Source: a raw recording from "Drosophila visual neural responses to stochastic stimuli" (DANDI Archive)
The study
The authors alter ion channel expression in single cell types of the fruit fly motion-detection circuit and ask how the timing of the inputs sets the speed tuning of the direction-selective T4 (light edges) and T5 (dark edges) cells. Mi1 is one of the excitatory inputs to T4.

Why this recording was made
It is one of many from flies of different genotypes, manipulated and control, imaged while viewing visual stimuli; it was not chosen for what it shows and may be uneventful. Here a living female overexpresses the potassium channel slowpoke in Mi1. Two-photon imaging (930 nm) of the optic lobe; GCaMP6f in T4 and T5 brightens as calcium rises. Left: fluorescence, fixed contrast. Right: dF/F against each pixel's 25th percentile in this clip, -33.1% (black) to +388.3% (white), dim pixels damped. The clip covers 0-59.69 s (195 frames, each averaging 4 raw frames, about 0.31 s), the start of a longer recording; times assume 13 Hz, though the series header says 3 Hz. Stimulus identity and timing in the clip are not stored. Frames appear already motion-corrected, which can leave black margins and jumps; horizontal stripes or uniform flicker are probably stray stimulus light. Scale and orientation are unknown, and no structures are labelled.

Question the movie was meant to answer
Does calcium fluorescence change in the imaged field during this minute and, if so, where, when and for how long?

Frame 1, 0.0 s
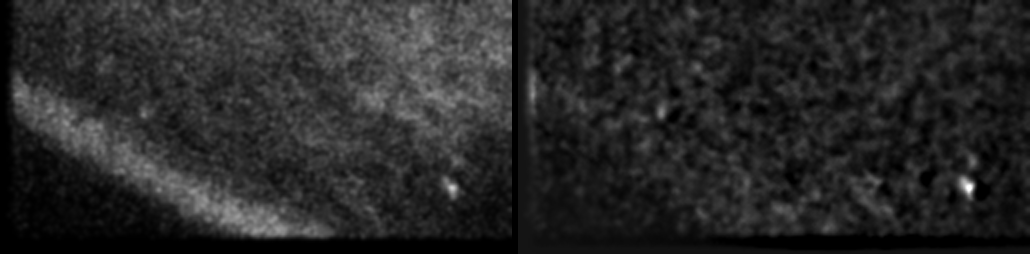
T4 and T5 cells, which compute the direction of moving light and dark edges, are mostly near their calcium baseline at the start of this clip. From other work, T4 dendrites lie in medulla layer 10 and T5 dendrites in lobula layer 1, and both send axons to the four layers of the lobula plate, each layer tuned to one direction (PMC5582866, PMC6797552). T4 cells compare inputs from neighbouring points in visual space, so the timing of those inputs sets their preferred speed. Mi1 supplies fast cholinergic ON excitation. Here it carries extra slowpoke, a calcium-activated potassium channel that should change how its voltage response rises and decays; T5 does not depend on Mi1 in the same way.

GCaMP6f outlines a smooth, continuous band, probably a layer of densely packed neurites, with more diffuse labelled tissue across from it. I cannot yet assign either to a neuropil. Neither stands out in dF/F, and the close-up shows only noise-like mottling, so there is no sign of a coordinated visual response. One compact spot away from the band looks far above baseline in dF/F, but the dark flanks beside it point to a steadily bright neurite or terminal that lies slightly displaced here, so it is weak evidence for calcium.

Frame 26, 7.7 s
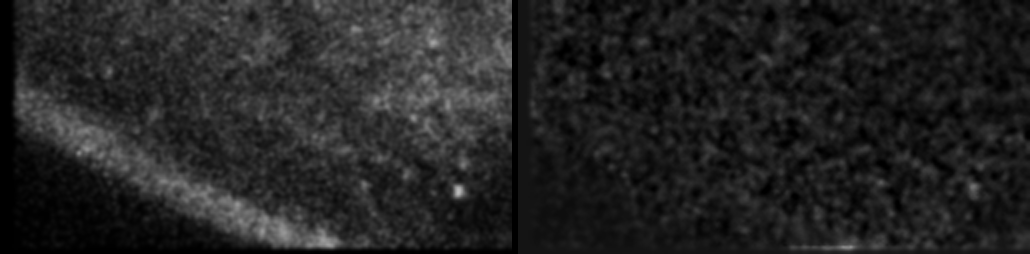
T4 and T5 neurites give a brief, weak calcium rise as the clip opens, then relax to baseline. From 0.6 to about 1.2 s a row of swellings in the tissue across from the band reaches a dF/F near 0.9, and the diffuse tissue and one end of the band rise more weakly with it. The row has faded by about 2.5 s. The compact spot is already back at its usual place by 0.6 s, so displacement does not explain a rise in these swellings. A response to the start of scanning or to the screen is possible, but nothing in the clip identifies the trigger.

The compact spot stays as bright as before in fluorescence yet no longer stands out in dF/F, which fits a persistently bright neurite or terminal. The streak where the band meets the image margin is a motion-correction edge.

The field then dims slowly, and by 7.7 s no neurite is clearly active. Moving edges usually drive strong T4/T5 signals, so effective motion drive was probably absent after the first seconds. Quiet cells cannot show what extra slowpoke in Mi1 does.

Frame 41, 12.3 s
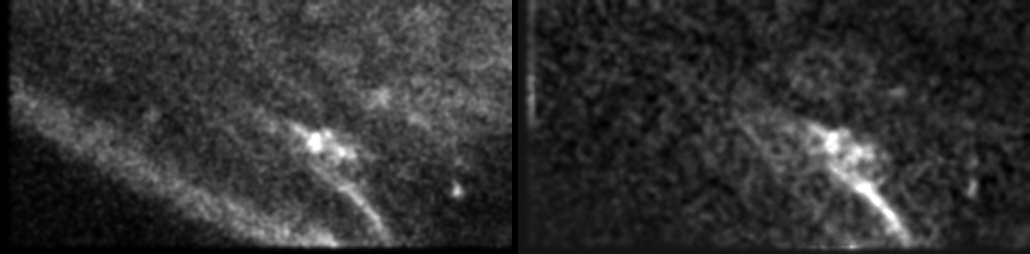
One neurite, or a small bundle, undergoes a strong local calcium rise, the strongest event so far. A thin curved process running off beside one end of the band begins to brighten at 10.5 s and reaches a dF/F near 1.8 at 11.1 s. It dips to about 1.2 at 11.7 s without returning to baseline, then climbs to nearly 4 at 12.3 s, together with a cluster of swellings near its inner end. GCaMP6f decays over a few hundred milliseconds, so calcium entry probably continued through the dip and then grew, though the sampling cannot show which way activity spread.

The process and its swellings resemble a T4 or T5 axon joining its arbor. The band shows no comparable rise yet, so this is not a field-wide response. The tissue-free corner of the field has been brightening since about 10 s. Neurons cannot cause that, so it is probably stray light from a brightening stimulus, and a visual trigger, such as a light edge entering these cells' receptive fields, is more likely than spontaneous firing. Stimulus identity remains unknown.

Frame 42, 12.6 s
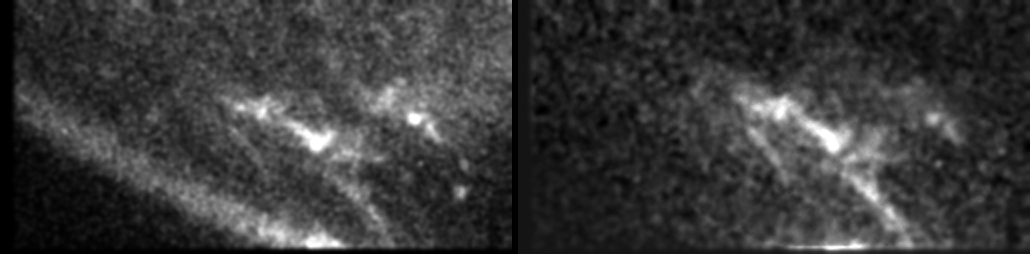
Calcium is now rising in neighbouring neurites, so the activity involves several T4 or T5 cells, not one neurite or small bundle. The strongest signal extends from the first swellings into a chain of varicosities roughly parallel to the band. A second thin process, barely visible at 12.3 s, brightens near the chain's far end, and a separate cluster on the opposite side also lights up.

Processes meeting a strip of swellings look like axons entering one terminal layer, probably in the lobula plate, though the anatomy is unlabelled. Because T4/T5 terminals are retinotopic, a moving edge should recruit neighbours in turn, and the chain is indeed extending away from the first process.

The band has started to respond too: its end beside the first process is raised by about half, while the rest stays near baseline and its outer boundary has not moved. A rise that begins at the end of the band next to the first active axon is what a dendritic layer mapping the same part of visual space would show.

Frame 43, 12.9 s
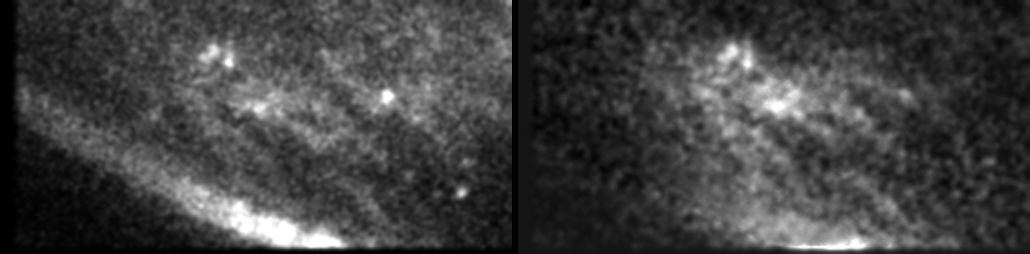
The calcium response is now travelling through a retinotopic set of T4 or T5 cells. It has largely left the first process and first swellings, stays strong at a patch near the chain's far end, and has reached two small swellings beyond it. From 12.3 s the centre of terminal activity has moved steadily in this one direction.

The band joins in strongly. Its end beside the first process now carries one to nearly two times its baseline fluorescence on top of baseline, the middle is only mildly raised and the opposite end is quiet. Its outer boundary stays where it was, so this is calcium in a layer of densely packed neurites and not displacement. The tissue between band and chain rises as well, as connecting axons would.

The first swellings lose roughly 60% of their signal in 0.31 s. That needs no change of depth, because a closely related indicator halves in about 0.28 s in fly visual neurons (PMC10060165). Successive recruitment of neighbouring columns by a moving edge explains band, axons and terminals together better than independent spontaneous firing.

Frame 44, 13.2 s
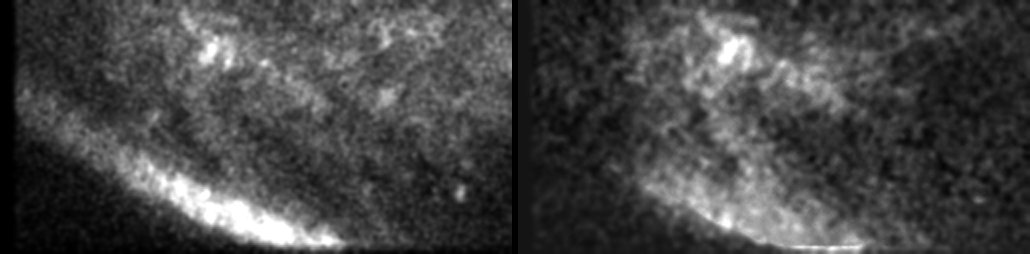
The calcium wave moves on through both parts of the T4/T5 population. Among the terminals, the two swellings beyond the chain's far end now carry the strongest signal, with a narrow curved connection between them, so they probably belong to one branching terminal or to close neighbours. The chain patch that was brighter at 12.9 s has fallen back.

In the band, the half beside the first process stands about two times its baseline above baseline, the middle is rising quickly, and the opposite end is still quiet. The signal front has therefore advanced along the band in the same direction as along the terminals. The outer boundary has shifted by only a small fraction of the band's width, and a shift cannot double or triple the fluorescence summed across it, so this is a genuine calcium rise shared by many neurites.

Matched progress in a dense layer and in separate terminals fits one edge crossing a retinotopic map, with the band as a probable dendritic layer. T4 dendrites in medulla layer 10 or T5 dendrites in lobula layer 1 could look like this.

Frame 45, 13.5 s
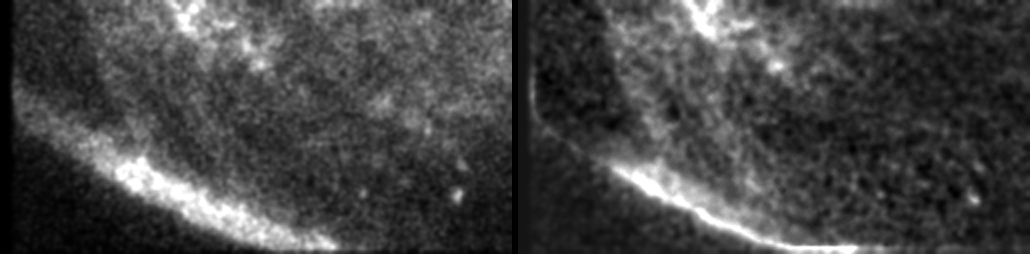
The wave of calcium reaches the next columns: a branched process farther on than the pair of swellings now carries the strongest terminal signal, and it was still rising at 13.2 s while the pair has already dropped by half. A smaller swelling nearer the old chain is also raised, so neighbouring cells overlap in time, but the centre of activity keeps moving the same way.

The band follows. Its middle has climbed to about 1.7 times baseline above baseline, and the part beside the first process has stopped rising. The thin, intense line along its outer edge is a displacement effect, because the tissue has now moved by a few per cent of the field and a bright layer covers formerly dark ground. The interior is strongly raised too, however, so the movement accompanies the activity and does not create it.

Weak streaks lie between the raised part of the band and the active terminals. They are probably axons of the responding cells. An advancing light edge remains the simplest cause, though the stimulus is not recorded.

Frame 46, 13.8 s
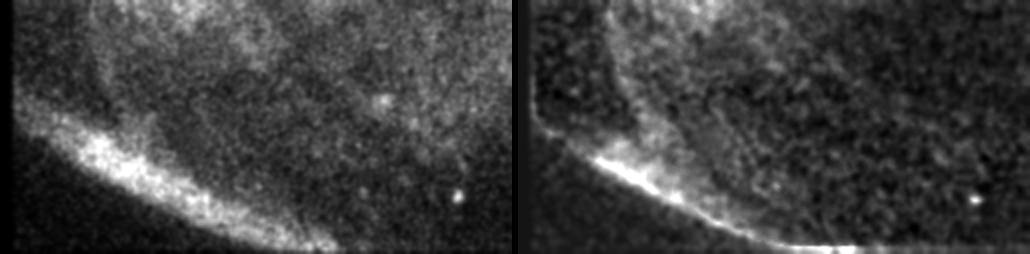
The calcium wave is leaving the part of the visual map in view. The branched process that peaked at 13.5 s has lost nearly half its signal and the swellings behind it have faded, with no new terminal taking over inside the field. The terminal burst therefore swept across these T4 or T5 arbors in about 1.5 s on the assumed clock, and the stepwise fading is compatible with GCaMP6f decay.

The band's peak has moved on as well. The middle is now at its highest, about two times baseline above baseline, the part beside the first process is declining, and the opposite end is starting to rise. A narrow strip from the diffuse tissue meets the band just where the band is now strongest. It has changed place along with the wave, so it is probably the bundle of axons from the newly active columns.

The band's outer edge remains a thin line because the tissue is still slightly displaced. That affects the edge, not the order in which parts of the band light up.

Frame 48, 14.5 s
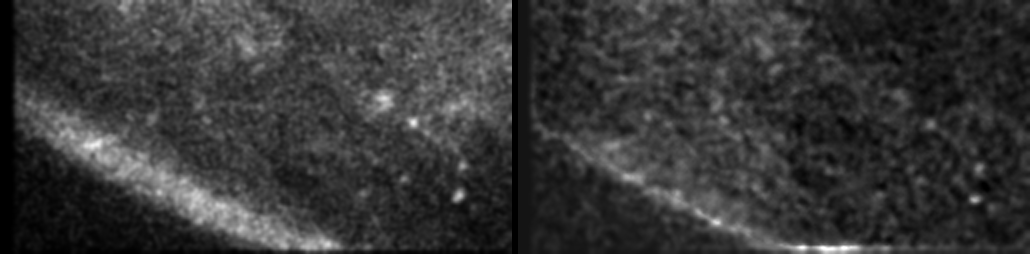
The T4/T5 wave has finished and its calcium is clearing. The end of the band opposite the first process is last, reaching its maximum at 14.2 s, so the peak has crossed the imaged band in roughly 0.9 s. By 14.5 s the whole band is falling, yet most of it is still nearly double its baseline, while the terminals show only faint remnants. Slower clearance in the band could mean that calcium lingers longer in these neurites, or that some input continues.

The strip joining the diffuse tissue to the band fades with the wave, as expected if it is a bundle of axons from the columns that were active.

Several small spots near the compact spot return to view with only slight dF/F. They are probably neurites near ordinary brightness, and the tissue, which moved by a few per cent of the field during the burst, is drifting back. The fly may have moved while responding, but the wave began before the shift, so movement did not produce it.

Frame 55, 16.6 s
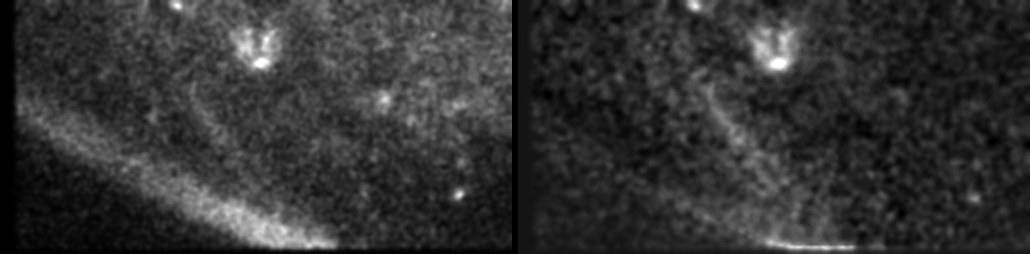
A compact, branched arbor, probably the terminal of one T4 or T5 cell or a few neighbours, enters a second, longer calcium episode. Its faint outline was already present at 14.5 s. It brightens at 14.8 and 15.1 s, pauses at 15.4 s, then climbs steadily to a dF/F above 3 at 16.6 s. The brightest swelling differs between the two peaks, so separate branches or overlapping cells may be active in turn. A signal held this long suggests repeated or continuing calcium entry rather than the decay of one brief influx.

A thin process between arbor and band becomes continuous at 16.0 s and stays weakly raised. It runs down to the stretch of band near the first process, which stays at 0.6 to 1 times baseline above baseline while the opposite end clears almost completely. That makes it a probable axon linking active dendrites to this arbor, although no junction with the arbor is visible. Another swelling at the field's edge lights up by 16.3 s.

The stray background light stays high through this time, so ongoing visual drive is likelier than spontaneous firing.

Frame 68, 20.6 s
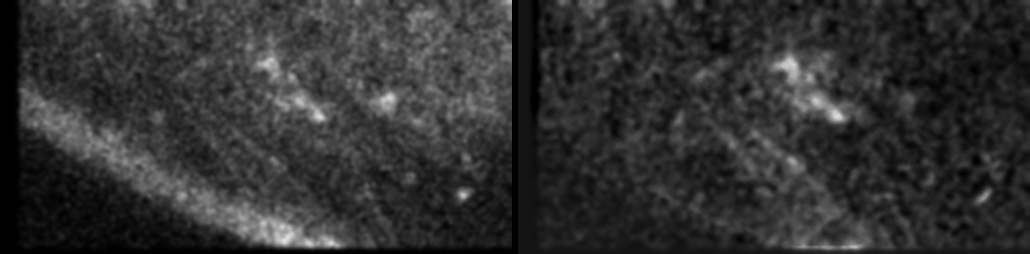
Calcium activity passes from the long-active arbor to a row of neighbouring swellings, probably the terminals of several T4 or T5 cells. The arbor stays strongly raised through about 19 s, brightest at one basal swelling, so calcium entry probably continued for over two seconds on the assumed clock. It weakens by 19.4 s as an adjacent swelling, faint at 18.5 s, brightens. By 20.0 s a broken chain extends away from the arbor, roughly parallel to the band, and at 20.6 s its far end is among the strongest signals.

At 17.2 and 18.5 s the thin process hooks toward the arbor while its other end meets the raised stretch of band, so it is probably an axon supplying it. By 20.6 s that path is faint and parallel streaks lie farther along, suggesting neighbouring axons. The raised stretch of band also declines over these seconds, from about 0.6-1 to 0.3-0.4 times baseline.

Terminals and axons thus shift together, back toward the first process and several times more slowly than the 12.3-13.5 s burst. Slow visual drive across the retinotopic map fits best, with background light still high, but the stimulus is unknown.

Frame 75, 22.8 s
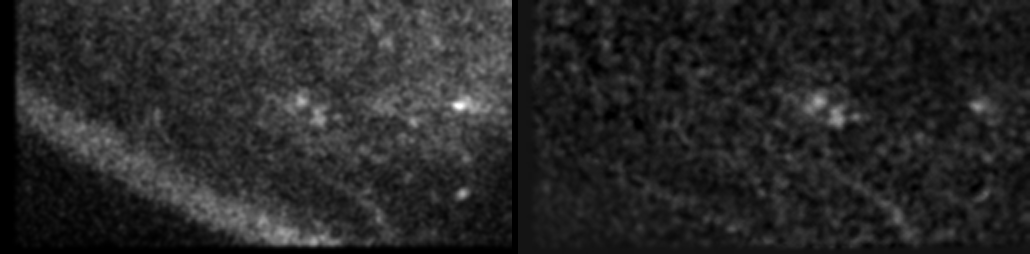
Calcium activity contracts to the far end of the chain: the cluster nearest the old arbor fades by 21.2-21.5 s, while two adjacent swellings stay raised. They step down at 21.5 s from a dF/F near 2.5 to about 1.6, then hold that level through 22.8 s. Because they outlast their neighbours by more than a second on the assumed clock, these T4 or T5 terminals probably had continuing calcium entry. A fluorescent swelling beyond the chain drops out at the same moment as the step, so a small depth change may contribute to it, but not to the plateau that follows.

The band is nearly back at baseline. The parallel streaks are lost by 22.2 s, and a single thin process farther along becomes clear at 22.8 s. It lies where the first process was active near 12 s and was partly visible at 20.9 and 21.2 s, so I don't count it as new activity. A separate swelling near the field's edge rises over 22.2-22.8 s, too far away to read as the next step of the chain.

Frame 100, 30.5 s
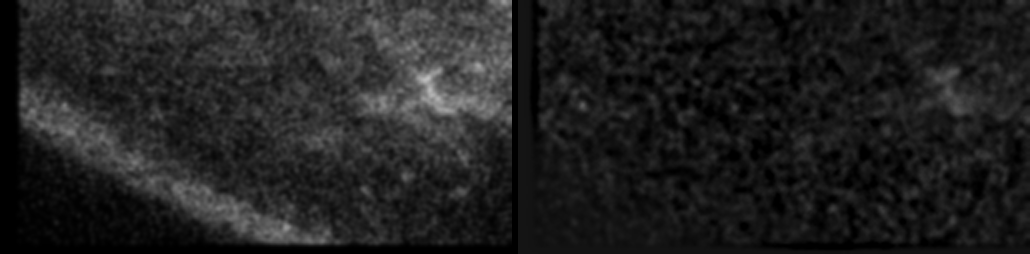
A second fast sequence crosses the probable T4 or T5 terminals, in the same order as the 12.3-13.5 s burst. A cluster in the diffuse tissue and a swelling near the first process brighten at 24.3-24.6 s, the paired swellings peak at 24.9-25.2 s, a third swelling at 25.2 s, and a U-shaped, branched arbor farther on at 25.5 s. The pair had held a plateau until a brief dip at 24.6 s. The third is gone by 26.5 s, the pair by 28.0 s and the U-shaped arbor by about 28.9 s, so neighbours keep calcium for different times.

This time the band hardly responds: no more than about 0.4 times baseline, and only weakly at its ends, against about two in the first burst. Stray background light is falling through 25 s, whereas it was rising then. A dark edge driving T5 terminals would explain terminals without the band, and it favours the band being T4 dendrites in medulla layer 10, though neither is proven.

From about 30 s a branched structure near the field's edge rises to a dF/F near 0.9. At 30.5 s the compact spot is lost for one frame, so a depth change probably dims this frame, but the rise began before it.

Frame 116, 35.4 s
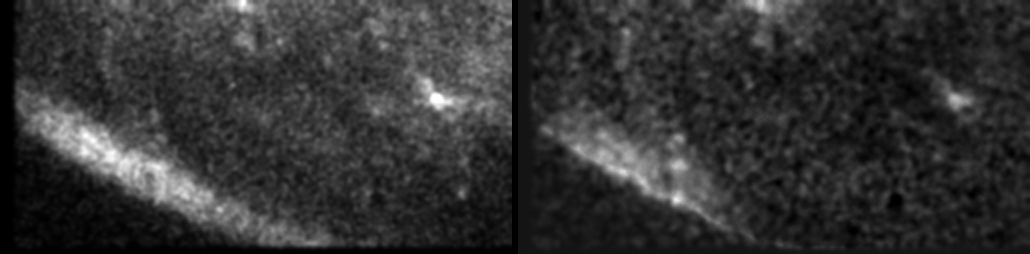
A branched arbor near the field's edge is in a sustained calcium episode. It strengthens to a dF/F near 1.9 by 32.0 s and stays there through 34.5 s, apart from a one-frame dip at 33.2 s when the compact spot also blurs. Several seconds of signal suggest continuing or repeated calcium entry into one T4 or T5 terminal, or a few overlapping ones. The band is at baseline meanwhile.

A row of swellings nearer the band responds separately. One brightens at 32.0 s and weakens at 32.6 s, then the whole row peaks at 33.8 s and fades by 35.1 s. Neighbouring arbors therefore again have different timing.

At 35.1 s the end of the band that responded last in the first burst brightens abruptly, and by 35.4 s that half stands one to one and a half times its baseline above baseline while the end beside the first process lags. A swelling appears at the tissue's opposite border. The band's outer boundary moves only slightly, so this is calcium in many neurites. Stray background light is climbing again, which suggests a new light edge, now entering from the other side of the map.

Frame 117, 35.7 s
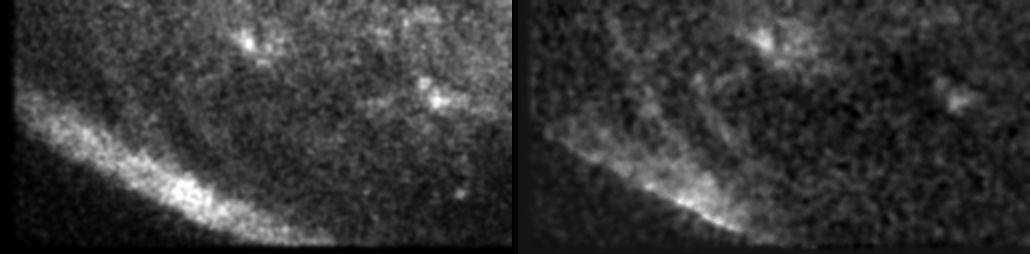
A second wave of T4/T5 calcium is crossing the map, in the reverse direction to the first. Along the band the peak has left the end where it began and now lies past the middle, at about 1.8 times baseline, with the part beside the first process rising. Among the terminals, the swelling at the opposite border has fallen and a neighbouring one, only a faint patch at 35.4 s, is now bright in both views with a dF/F near 2.6. Terminal activity has thus stepped the same way as the band.

The tissue has shifted by only a small fraction of the band's width, so tilting or displacement cannot carry a peak along the layer; the thin bright outer edge is the part that displacement adds. Thin streaks between band and terminals become faintly visible and are probably axons of the newly recruited columns.

The branched arbor near the field's edge barely changes position and weakens slightly, so its long episode runs separately from this wave. A light edge moving opposite to the first one would produce this order, since T4 subtypes for all directions share medulla layer 10.

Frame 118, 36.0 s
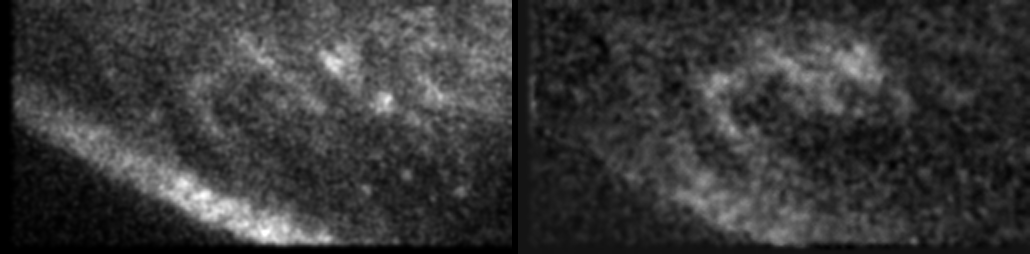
The reverse wave moves on to the next T4/T5 columns. The swelling that led at 35.7 s loses about half its dF/F in one frame and falls further behind, a drop within reach of GCaMP6f decay, while a swelling farther along jumps from near baseline to a dF/F of about 2. Between them lies an arc of patchy neurites that hooks back toward the band, probably axons of the active columns bending into their terminal layer.

The band agrees with this. Its starting end has nearly cleared, the middle is falling, and the peak now lies in the half beside the first process, at about 1.2 times baseline. A second, fainter strip of terminals nearer the band is also raised, so more than one terminal layer may be responding.

The outer edge has gone from the band's dF/F as the tissue returns to place, yet the interior stays raised, which confirms that the interior signal was calcium. The branched arbor near the field's edge has dimmed to about half, so its long episode is ending.

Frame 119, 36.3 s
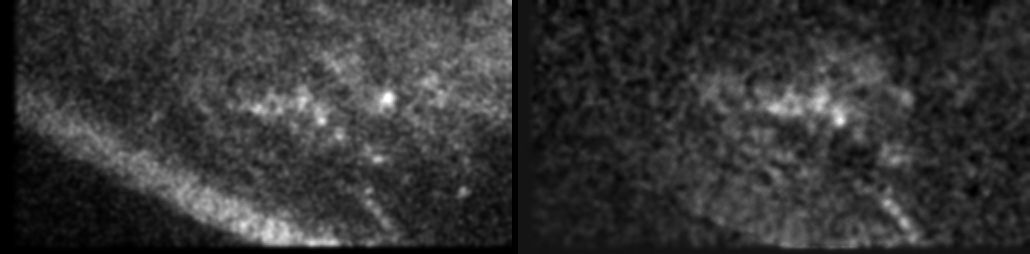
The reverse wave reaches the last columns in view. A row of swellings, probably terminals of several T4 or T5 cells, now carries the strongest signal, including the pair that was active around 21-25 s, and the thin beaded process beside the band is raised again. That process led the first burst, so in this wave it comes at the end, as reversal of direction predicts.

The band's remaining signal is concentrated at the same end, about 0.8 times baseline beside the process, and has almost gone from the end where the wave began. The hooked arc and the swelling at its tip have faded by about half. Band, axons and terminals have therefore been recruited in matching order over roughly 1.2 s on the assumed clock.

The tissue is back near its usual position, so depth explains little here. Small spots lie between row and process without forming a continuous path, so I cannot say which terminal this axon supplies. Whether the row's activity will outlast the wave cannot be told from one frame.

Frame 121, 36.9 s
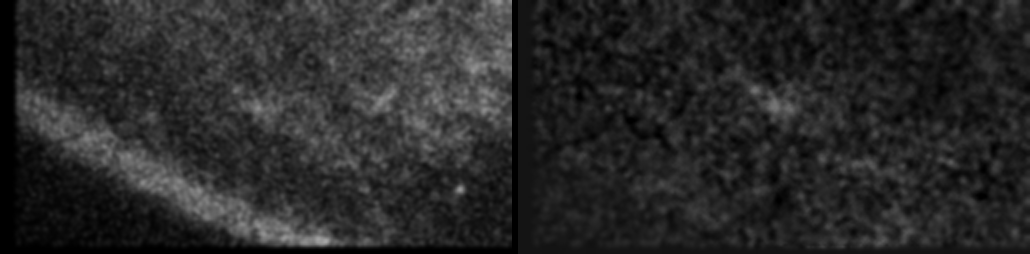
The reverse wave has passed, and calcium in the probable T4 or T5 terminals falls over about 0.6 s on the assumed clock. The swellings do not fade together. By 36.6 s those in the middle of the row have mostly dropped out, while a cluster at one end and a swelling toward the beaded process stay raised. By 36.9 s only the end cluster remains, still about one baseline above baseline. This uneven decay could reflect calcium clearing from inputs that stopped at different times.

The band clears in parallel, from about 0.8 to below 0.3 times baseline even at the end reached last, and keeps its shape. A bright swelling beyond the row dims by 36.6 s, and since it too had risen with the wave its fading is probably calcium clearance. The small spot near the field's edge stays equally sharp throughout, so lost focus is unlikely to explain the decline.

The beaded process fades as its terminals do, consistent with an axon whose column has finished responding.

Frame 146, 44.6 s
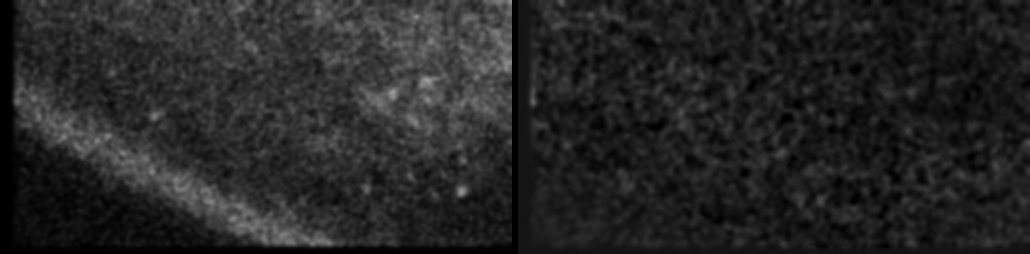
Calcium in the end cluster of probable T4 or T5 terminals does not stop with the burst; it declines over several seconds before the field falls quiet. At 38.2 s the trace sharpens into two adjacent swellings, holding close to one baseline above baseline until about 39 s. It then becomes patchy, with a faint, diffuse remnant of about half that level from 40.9 s until roughly 42.5 s. Nothing stands out after 43 s.

A tail lasting about six seconds on the assumed clock is far too long for GCaMP6f decay after one brief influx, so weak calcium entry probably continued. The stray background light stays high through the whole tail, so sustained visual drive to these few cells is possible even though their neighbours and the band are at rest.

The small spot near the field's edge dims somewhat at 42.2 and 43.4 s, but it is sharp again at 44.6 s while the cluster remains absent, which favours a real return to baseline over lost focus. Other swellings visible then show little dF/F and are probably resting neurites.

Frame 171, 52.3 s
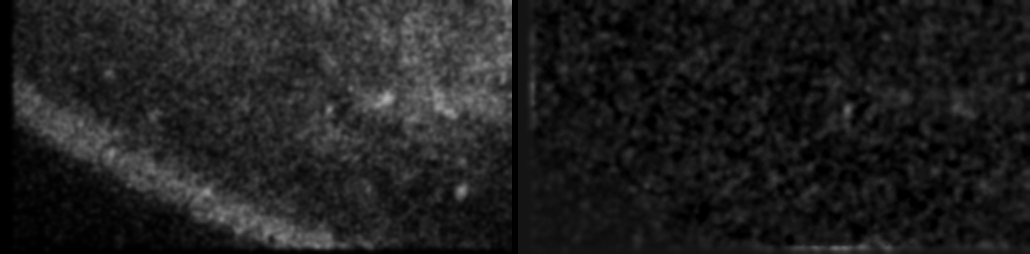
T4 or T5 terminals break the quiet with a short, moderate calcium sequence. At 48.3-48.9 s, peaking at 48.6 s, adjacent swellings with a side branch at the border of the diffuse tissue rise to a dF/F near 0.5. As they fade, a second group of swellings nearer the band rises, peaks at about 0.9 at 49.2 s and is nearly gone by 50.2 s. Each episode lasts about one second on the assumed clock, consistent with brief influx and GCaMP6f clearance. The small spot near the field's edge stays clear at 49.8 s, which favours a real calcium fall.

The same two regions also opened the 24.3-25.5 s sequence, in the same order and again without any rise in the band. Stray background light is falling on both occasions. A dark edge reaching T5 cells would explain terminal activity without the band, so local visual drive is likelier than spontaneous firing, although the sequence does not continue across the field this time.

At 52.3 s two swellings in that region reappear with little dF/F; a depth change is the likelier cause.

